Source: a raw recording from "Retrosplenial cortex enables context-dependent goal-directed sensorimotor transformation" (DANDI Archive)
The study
Thirsty head-fixed mice learn to lick for water within 1 s of a 3 ms deflection of one whisker, but only while one of two background noises plays; licking after a 10 ms tone is always rewarded. The authors ask how context changes the flow of cortical activity from sensation to movement.

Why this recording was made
It is one of many, from a calcium-insensitive control. Awake mouse PB191 (female, C57BL/6 in the file) carries GFP (line inferred), so brightness changes reflect blood, movement or stray light, not calcium. One grey panel shows dF/F of the left dorsal cortex through the cleared skull; single cells are not resolved. Anterior is right, lateral up, midline along the bottom; the top right corner is outside the brain and can flicker with movement. Scale: -1.6% (black) to +4.4% (white), relative to each pixel's 25th percentile in the clip. Each of 200 frames averages 15 raw frames (100 Hz), about 0.15 s apart, 0 to 29.85 s. Lightly smoothed, enlarged 2x; original pixels presumably 27.8 µm. No haemodynamic, motion or bleaching correction was applied here. Pink noise (whisker rewarded): whisker deflection 2.9 s, no lick response; tones 12.8 and 23.4 s, first licks about 13.5 and 24.3 s, both with water. Other movements are not listed.

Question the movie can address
Does the non-calcium signal change around stimuli, licking or at other times, and if so where and when?

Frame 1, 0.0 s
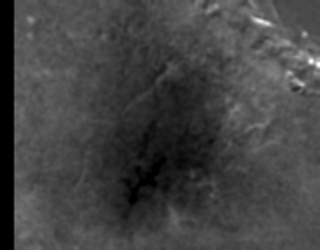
Neurons of the left dorsal cortex here carry GFP (the line is inferred), whose brightness does not follow calcium, so this mouse shows what blood and movement alone can do to a widefield signal. Haemoglobin absorbs both the exciting and the emitted light. When active neurons and arousal signals relax arteriolar smooth muscle, vessels widen, blood volume rises and fluorescence falls, typically over about a second or more. The trial will test whether a whisker deflection, tones, licking or other movements drive such changes, which could be mistaken for neural activity in a calcium-indicator mouse.

The cortex is not at a uniform resting level before any listed stimulus. A broad central territory, reaching from near the midline toward lateral cortex, is dim, and within it a branched vessel, with finer side branches, lies at or below the bottom of the scale. This probably reflects extra blood there, perhaps a dilated pial artery and its downstream bed, following earlier unlisted movement or spontaneous vasomotion; one frame cannot decide. Posterior and far anterior cortex sit close to their own baseline. Paired bright and dark edges along the anterolateral margin and some other vessels suggest slight brain displacement rather than altered blood volume.

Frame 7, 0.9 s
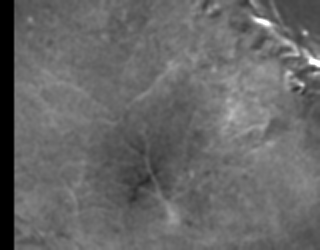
The dim central cortex is losing its extra blood: fluorescence there rises by about 1.2 to 1.6%, nearly all of it in the first half second, and the dim territory retreats from lateral cortex toward the branched vessel near the midline. That vessel's dark silhouette thins and fades but stays darkest, as expected if a dilated pial artery is regaining tone while its downstream bed empties. This progression favours the blood-volume reading over brain displacement for the broad dimming, though not what triggered it. Auditory and far anterior cortex brighten by nearly 1% in the same steps, and an anterolateral patch by more, so part of the rise is shared by the whole cortex: blood may fall there too, or light or focus may change.

A different process appears only at 0.9 s. A thin bright line emerges abruptly across the dark vessel, while edges sharpen along other vessels and the anterolateral margin. Such a sudden, edge-bound change probably means the mouse moved and its brain shifted slightly; no behaviour is listed here to confirm it.

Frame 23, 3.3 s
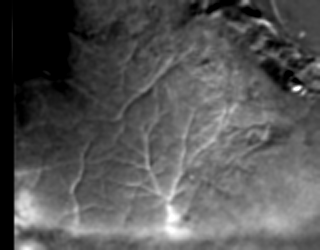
The central cortex refills with blood and then empties again before the whisker deflection, so the earlier emptying was not a lasting return to rest. The movement-like edges of 0.9 s are gone by 1.4 s. Central and lateral territories dim in one quick step by 1.2 s, then more slowly, reaching their darkest near 2.0 s with the branched vessel dark again, and recover by 2.9 s, most strongly in anterolateral cortex. The first step follows the movement too closely for dilation and is probably optical; the slower trough about a second later fits dilation, triggered by movement or arising spontaneously.

Within about 0.4 s of the deflection, the veins converging on the midline turn pale, faintly in the frame at 3.15 s and strongly by 3.3 s, most of all toward the midline sinus. They pale across their full width, so they have probably lost blood, as large draining veins do at the start of locomotion, perhaps compressed by rising intracranial pressure (PMC11931294). Paired edges along a lateral vessel, clear only at 3.3 s, suggest the brain also shifts anteromedially, perhaps in a startle or body movement. The sharply bounded posterolateral darkening is too abrupt for blood volume, more likely shifted optics or shadow. Without a calcium indicator, none of this reports whisker-evoked spiking.

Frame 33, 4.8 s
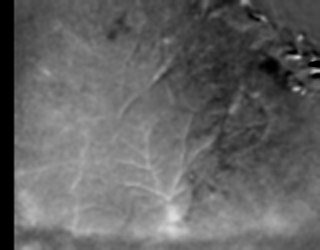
The mouse probably held a shifted posture for just over a second, then largely relaxed it. The posterolateral shadow halves by about 3.5 s, shrinks toward the posterior margin and is gone by 4.8 s. The draining veins and their midline confluence instead stay pale until 4.5 s, then fade over several frames and are still faintly pale at 4.8 s. These different time courses suggest separate causes: something shading the brain from outside, and veins short of blood while the movement or posture lasts. Paired edges along the lateral vessel show that the brain stays displaced as well.

Anterolateral cortex is probably filling with blood. It begins to dim near its margin at about 4.2 s, and by 4.8 s has lost about 1.3 to 1.6%, with darker vessel segments among the pale ones. A delay of about a second after the movement began fits arteriolar dilation. Posterior and lateral cortex instead brighten gradually, so any dilation is regional. With the deflection and movement so close together, neither can be named the trigger, but no lick response was recorded, so the filling does not depend on licking for water.

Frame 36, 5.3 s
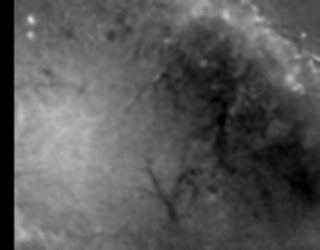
Blood is probably filling anterior cortex further while the superficial veins swing from pale to blood-dark. The dim anterolateral territory deepens and spreads toward the midline and far anterior cortex, where fluorescence falls by very roughly 1 to 2%. A vessel running through it darkens steadily, as a dilating pial artery would. Posterior cortex stays bright, so the response remains regional. The last drop is 0.5 to 0.8% in one frame interval; arteries can fill a territory that fast, but the veins and margin change in the same step, so an optical part is likely too.

The veins fade almost to background by 5.1 s, and at 5.3 s the converging branches and their midline trunk stand out dark. The anterolateral margin's paired edges also weaken by 5.1 s, consistent with the brain moving back. The margin then brightens abruptly, suggesting another small movement or stray light. The veins invert along their length before new paired edges form, so the emptied veins have probably refilled past their usual volume; in other mice draining veins also rise above baseline after their early loss (PMC11931294). A focus shift could still mimic it.

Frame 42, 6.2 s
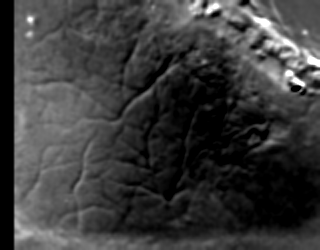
The mouse probably moves again, strongly enough to shift its cortex, though no stimulus or listed lick falls here. The dark midline veins fade by 5.4 s and turn pale by 5.6 s, while the anterolateral margin breaks into intense bright and dark pairs. By 6.2 s vessels of differing orientation mostly carry a dark edge on their lateral or posterior side and a paler one opposite, as if the brain slid posterolaterally, the reverse of its shift after the deflection. The slide develops only after 5.3 s, so it does not explain the veins' darkening then.

Far anterior cortex recovers slightly until 5.8 s, but then most of the cortex dims steeply within about 0.3 s, and anteromedial cortex falls to the bottom of the scale. Rising blood volume may contribute, since anterolateral cortex was already dim and arteries can fill a territory this fast. But the fall reaches nearly the whole cortex at once while the brain is displaced, so altered light or focus probably adds to it; without a calcium indicator, it cannot report neuronal silencing.

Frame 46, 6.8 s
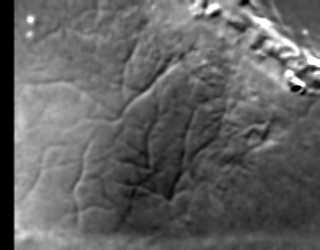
The sudden anterior darkening was mostly not blood: anteromedial cortex rebounds from the bottom of the scale by roughly 1% in a single frame interval, by 6.3 s, far faster than arterioles could constrict and empty their bed. Yet the paired edges along vessels and the anterolateral margin barely change, so the brain probably stays displaced. A brief change in light or focus therefore fits better than the sideways shift itself. The venous confluence at the midline turns pale in the same step and fades by 6.6 s, perhaps briefly squeezed or defocused.

A slower process follows. Anterolateral cortex brightens gradually to 6.8 s, consistent with the blood that built up from about 4.1 s now draining. The central wedge between the converging vessels lags and stays dim, while a vessel segment just beside it, near the midline, darkens through 6.6 to 6.8 s. Blood probably still lingers or collects there, although continuing displacement could sharpen that dark line.

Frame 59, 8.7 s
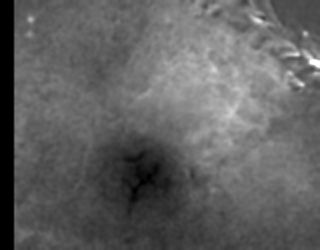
Blood pools in central cortex near the midline while the mouse's brain slides back toward its usual position in steps. The branched central vessel darkens from about 7.0 s and stands out as a tree by 7.7 s, as a dilating pial artery would. It is the tree that was dark at 0.0 s, so this territory probably dilates repeatedly. The veins flash pale at 7.4 s, as in earlier movements. Paired edges along the vessels weaken by 7.8 s, partly return at 8.4 s and are almost gone by 8.7 s, so another brief shift probably interrupts the return. The vessel stays dark after the edges vanish, so displacement does not explain it. No stimulus or listed lick falls here.

At 8.1 s a rounded area around the vessel plunges to the bottom of the scale, hiding its true depth, and mostly lifts by 8.4 s, although the core stays near the bottom until 8.6 s. Anterior, lateral and posterior cortex dip by about 0.5 to 0.9% at the same moment, so a brain-wide change, optical or vascular, rides on the local pool.

Anterolateral cortex brightens by about 1.5%, consistent with further draining, though its last step coincides with realignment.

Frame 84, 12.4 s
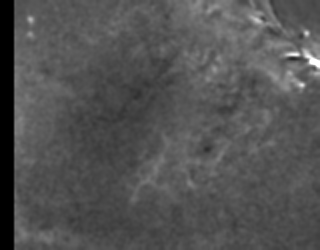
The central cortex drains its pool of blood over about two seconds, a pace that arteriolar constriction can explain. The pool shrinks and fades by 10.5 s, regaining about 1.5%. Its branched vessel thins, then turns pale and stays so at 12.4 s without obvious paired edges, suggesting it has narrowed below its usual calibre. This strengthens the pial-artery reading. As the pool fades, the midline vein and a converging branch darken, clearest at about 10.5 s. They may be carrying the drained blood, although similar vein darkening at 5.3 s came with movement.

The mouse probably moves near 11.3 s: edges sharpen along vessels, most on a lateral one, and mostly fade by 11.8 s, so the brain returns quickly. A lateral-to-central band then dims, perhaps early dilation. Anterolateral cortex, however, was already losing fluorescence from 9.3 s, about 1 to 1.5% in all, so this movement did not start that refilling. By 12.3 to 12.4 s a dark spot appears on an oblique anterior vessel. The cortex is now fairly even, but not still, just before the tone.

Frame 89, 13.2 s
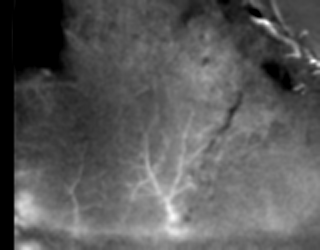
The mouse probably starts moving between the tone and its first lick, and its brain and superficial veins change with it. Little happens in the first frame interval after the tone beyond slight, widespread brightening. By 13.1 s, roughly 0.3 s after the tone and before the first listed lick near 13.5 s, the midline venous confluence turns pale and the anterolateral margin darkens. By 13.2 s the veins are intensely pale along their branches, a second posterior vein joins them, and a sharply bounded posterolateral shadow appears, as after the whisker deflection.

The veins pale without the paired edges of a sideways slide, and a dark anterior vessel stays sharp in the same frames, so defocus is an unlikely main cause. The veins have probably lost blood, as draining veins do at the start of locomotion, perhaps under raised intracranial pressure (PMC11931294). Anteromedial cortex brightens too soon for arteriolar constriction alone. In a calcium-indicator mouse, this could pass for activity linking sound to licking.

That dark vessel segment in anterior cortex sharpened by 12.6 s, before the tone, so the tone did not cause it; dilation or a slight shift could.

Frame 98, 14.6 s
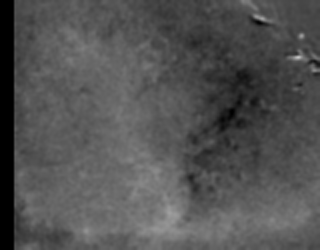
The mouse probably holds the posture it took up before licking, then relaxes it as blood builds up in anterior cortex. The posterolateral shadow grows through 13.5 to 13.8 s, shrinks by 14.1 s and is gone by 14.6 s. The midline veins are palest between about 13.35 and 13.8 s and fade as the shadow retreats. Edges sharpen along a lateral vessel at 13.5 and again at 14.1 s, suggesting small shifts, perhaps from licking. The same pairing of shadow and pale veins followed the whisker deflection, when the mouse gave no lick response, so it probably reflects a body movement rather than licking itself.

Anterior cortex loses about 1.5% between 13.2 and 14.6 s, the larger part after 13.8 s, along an oblique band around the dark vessel segment. That vessel's outline broadens into patchy dark tissue by 14.6 s, as expected if a pial artery and its downstream bed are filling. The lag of up to about a second after movement began resembles the filling at 4.8 s, and the posture is still held when the decline starts, so relaxation does not explain its beginning. Tone, movement, licking and water are too close together to name the trigger.

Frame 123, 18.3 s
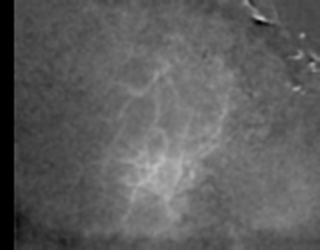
Blood filling in anterior cortex peaks and then reverses into constriction, completing a slow cycle after the tone and licking. The dark anterior vessel and its surround are darkest from about 15.0 to 15.6 s, 2.2 to 2.8 s after the tone, recover by 16.5 s and leave only a thin dark line by 17.1 s. By 18.3 s that vessel is pale. A dilated pial artery regaining tone and narrowing below its usual calibre would do this. Central cortex drains alongside it, and by 16.7 to 17.1 s a pale branched line marks the vessel that was dark at 8.7 s, probably the same artery narrowed.

At 17.3 s the mouse probably repeats the movement seen after the stimuli, with no stimulus or listed lick. Within one frame interval the midline confluence and its branches turn pale and the anterolateral margin darkens, while a weaker posterolateral shadow grows to about half its earlier extent by 17.6 s and is gone by 18.0 s. This combination is therefore not specific to stimuli. The veins stay partly pale at 18.3 s, so the spreading pale tree now mixes emptied veins with narrowed arteries. Posterior cortex dims by very roughly 1% through 17.7 s, partly beneath the shadow, then partly recovers.

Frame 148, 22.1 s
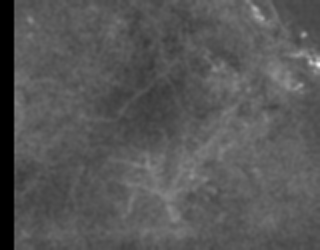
Central and lateral cortex probably refills with blood while the anteromedial tissue stays comparatively drained, again without any listed stimulus. The cortex dims slightly at 18.9 s and brightens again near 19.7 s. Then, over about a second, central, lateral and posterior territories lose roughly 0.7 to 1.5%, reaching their darkest near 20.6 to 20.9 s. This pace suits arteriolar dilation, although the lateral vessel stays pale within the dim tissue, so it is not visibly the dilating source. The pale tree, probably emptied veins together with narrowed arteries, shrinks toward the midline and fades.

The whole cortex next brightens by about 1% between 20.9 and 21.3 s. Vessel edges sharpen only at 21.5 s, so that brief probable movement did not start the brightening; draining blood or changing light could. By 22.1 s those edges have faded and the central dimness partly returns, although posterior cortex stays brighter than at 20.9 s. The cortex again enters the pre-tone period unsettled.

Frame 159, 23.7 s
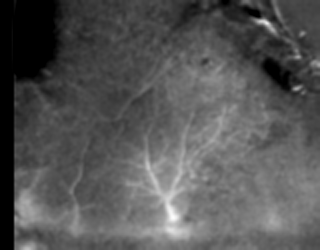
The mouse probably makes the same body movement after this tone as after the first, again before licking. At 23.4 s the veins are faint, but by 23.7 s, about 0.3 s after the tone and 0.6 s before the first listed lick, the midline confluence and its branches are intensely pale, a second posterior vein joins them and a sharp posterolateral shadow appears. The anterolateral margin darkens too. This pairing has now followed all three stimuli, including the unlicked whisker deflection, so licking is not needed for it. Its weaker, unlisted appearance at 17.3 s shows that the mouse also makes the movement without a listed stimulus; here a startle or postural response to the tone is likely. Loss of blood from the veins remains the better reading of their paling, though some focus change may contribute.

Before the tone, the central blood pool probably drained: its dimness faded by 22.8 s while an oblique anterior band brightened. The rise of about 1% in 0.3 s reaches nearly the whole cortex, so altered light or focus may contribute. Vessel edges sharpened at 23.1 s and faded by 23.4 s, suggesting a brief movement, while faint central dimness returned.

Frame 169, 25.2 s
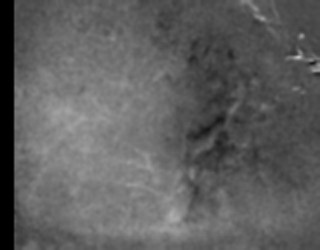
The mouse reaches the peak of its post-tone posture before it licks, then relaxes as blood probably fills anterior cortex. The posterolateral shadow is largest near 23.9 s and the midline veins palest at 24.0 to 24.15 s, ahead of the first listed lick near 24.3 s. Both are receding by 24.4 s; by 25.2 s the shadow is gone and only faint venous branches remain. Licking therefore did not start this change, although preparation to lick could still belong to the movement.

A dark line beside the venous confluence appears by 24.4 s, extends along an oblique anterior vessel by 24.9 s, then broadens into patchy dark tissue by 25.2 s. Anterior cortex loses about 1.3% from 24.75 s in steady steps, as filling through an artery would, although a pale line alongside suggests realignment contributes. The place repeats that of the first tone and of the unlicked deflection, and the lag after movement began is again about a second, favouring dilation of the same pial artery and its bed. Posterior and lateral cortex instead brighten by about 1 to 1.7%, mostly by 24.75 s while the shadow is still receding, so recovering light may explain more than draining blood.

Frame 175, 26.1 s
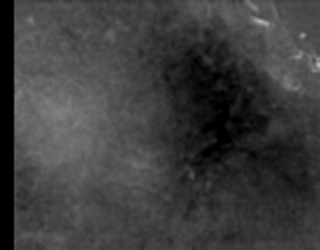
Blood fills the anterior cortex to its peak for this trial. The oblique vessel and its surround darken over about 0.4 s, the tissue losing at least 1.3%, and from 25.6 s the vessel core sits at the bottom of the scale, hiding its true depth. The pale line beside it fades as the vessel becomes a continuous branched silhouette, so realignment explains less of this darkening than of the previous step, and dilation of a pial artery and its bed explains more. The trough, from about 2.3 to 2.7 s after the tone, matches the first tone's timing and place. Decline then stalls, and the core looks slightly narrower by 26.1 s, perhaps beginning to constrict.

Posterior and midline cortex dim by about 1 to 1.5% over the same interval, so the anterior filling rides on a broad decline. The widest single drop, from 25.5 to 25.6 s, coincides with brightening of the strip along the anterolateral margin, so tilt or altered light may add to the blood. The pale veins mostly fade. With calcium indicator, this could pass for reduced activity after reward.

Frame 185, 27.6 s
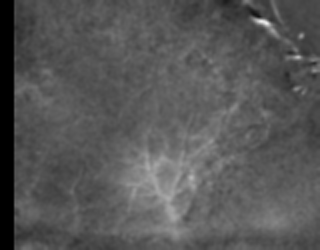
The anterior cortex drains the blood that peaked after the tone. The dark vessel and its surround regain roughly 1%, about half of it by 26.4 s, and the broad dimness is nearly gone by 26.9 s. A dilated pial artery regaining tone would do this, as after the first tone, although the quick first step leaves room for returning light or focus. Medial central cortex brightens from 26.4 s, whereas posterior cortex dims gently through 27.3 s, so blood volume again does not change in unison.

By 27.6 s the mouse has probably moved again, with no listed stimulus. The midline venous confluence and its branches turn pale abruptly, a second posterior vein joins them, and the anterolateral margin darkens with paired edges. No sharply bounded posterolateral shadow has appeared by then. Like the weaker event at 17.3 s, this shows that pale veins do not mark a stimulus response; they probably mark movement. Pale lines now follow much of the oblique anterior vessel's course, but with this movement they cannot show that the artery has narrowed below its usual calibre.

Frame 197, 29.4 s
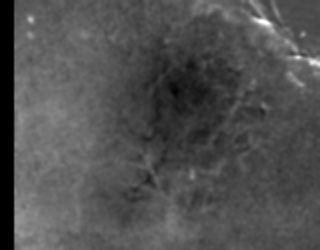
The mouse probably makes a stronger, multi-step movement without any listed stimulus, and its superficial veins probably lose and regain blood within a second. The midline confluence is intensely pale by 27.8 s, with the anterolateral margin dark and a small posterolateral shadow flickering, before any clear sideways slide. It inverts to dark by 28.4 to 28.5 s, almost vanishes by 28.8 s and is pale again at 29.1 to 29.3 s. Emptying followed by overfilling would do this, although focus change may contribute. Paired edges on lateral and posterior vessels suggest a separate process: the brain shifts anteromedially at 28.1 to 28.2 s, the opposite way by 29.0 s, and back at 29.3 s. Nearly the whole cortex brightens by about 1% between 28.4 and 28.7 s.

Central-to-lateral cortex then dims steeply. A faint patch at 29.1 s becomes a broad dark territory by 29.4 s, losing very roughly 1 to 2%, as the pale veins fade and the margin brightens. The lag of over a second after the veins paled at 27.6 s, and short dark vessel segments, fit arteriolar dilation, and arteries can fill a territory this fast. But midline and far anterior cortex fall in the same step as the brain moves, so an optical part is likely.

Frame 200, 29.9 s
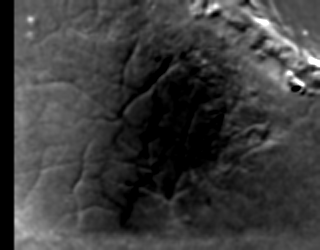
The mouse probably shifts its brain abruptly again, with no listed stimulus, while blood probably builds up in the central cortex. By 29.6 s vessels gain dark posterolateral edges with pale ones opposite, and the anterolateral margin breaks into intense pairs, repeating the apparent posterolateral slide of 6.2 s. These edges then barely change, so the brain seems to stay displaced.

Against that fixed pattern the central territory keeps darkening, much of it reaching the bottom of the scale by 29.7 to 29.9 s, which hides its true trough. A branched dark vessel crossing a pale vein near the midline broadens, as a dilating pial artery would. It follows the tree that was dark at 0.0 and 8.7 s, and the dimness has not rebounded, so blood probably makes up much of it. Still, posterior cortex dims too, so altered light or focus may contribute. The clip ends before recovery could separate them, but such large unlisted changes rival those around stimuli.

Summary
In this mouse GFP brightness does not follow calcium, so blood absorption, brain movement and light shape the signal. Two vascular territories appear to fill and drain over seconds, probably as pial arteries dilate and constrict. A central branched vessel and its bed are dark at 0.0 s, partly drain by 0.9 s, refill by about 2.0 s, fill again from about 7.0 to 8.7 s and drain by 10.5 s. An anterior territory dims after the unlicked whisker deflection (from about 4.2 s) and after both tones, with troughs at 15.0 to 15.6 s and 25.6 to 26.1 s, then recovers.

Faster changes overlie these cycles. Midline veins turn pale and a posterolateral shadow appears within about 0.4 s of the deflection and both tones, probably through body movement. The same pairing occurs more weakly at 17.3 s without a listed stimulus, and veins pale again from 27.6 s. At 6.2 and 29.6 to 29.9 s, also unlisted, paired vessel edges suggest the brain slides posterolaterally, while broad cortex dims. That final dimming probably mixes blood and optics; the clip ends before recovery.

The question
The movie partly answers it. Yes, the non-calcium signal changes by roughly 1 to 2% or more, around stimuli and at other times. After the deflection (3.3 s) and before first licks (13.2, 23.7 s), midline veins pale and posterolateral cortex is shadowed. Anterior cortex then dims from about 1 s and is darkest about 2.2 to 2.8 s after the tones; after the deflection it dims in the same place by 4.8 to 5.3 s, before a further movement obscures its end. Central and anterior cortex change as strongly without listed events (0.0, 6.2, 8.1, 29.9 s). The early changes precede licking, and the deflection shows that neither they nor the anterior dimming need a lick response or water. Stimulus and movement cannot be separated as triggers. One deflection, two tones and one mouse cannot establish reliability, nor can the movie fully separate blood from displacement and light.

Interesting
1. The anterior territory fills after all three stimuli, with or without a lick response, while the central vessel darkens mainly at unlisted times. Stimulus-linked movement or arousal may drive the first. The territories are not strictly separate: in another recording from this mouse both fill together after a rewarded whisker deflection. Confidence is moderate for the pattern, low for the cause. Dual-wavelength reflectance imaging with pupil and face video, across many rewarded and unrewarded stimuli, would test it.

2. Midline veins pale within about 0.3 to 0.4 s of each stimulus, and at 17.3 and 27.6 s without one. A dark anterior vessel stays sharp while they pale after the first tone, so defocus is an unlikely main cause. Large draining veins in other mice lose blood at locomotion onset, possibly squeezed by raised intracranial pressure (PMC11931294). Three other control recordings, one of them from this mouse, show the same paling after a deflection. Confidence in venous blood loss is moderate, in squeezing low. Fast two-photon imaging of vein diameter with intracranial pressure recording would test this.

3. The posterolateral shadow followed all three stimuli but also appeared, smaller, at 17.3 s, so it marks a movement rather than a stimulus. Its sharp border does not fit blood flow. A moving ear casting shade is one guess, at low confidence; a startle or postural reflex could produce it. Synchronised ear video and light shielding would test this.

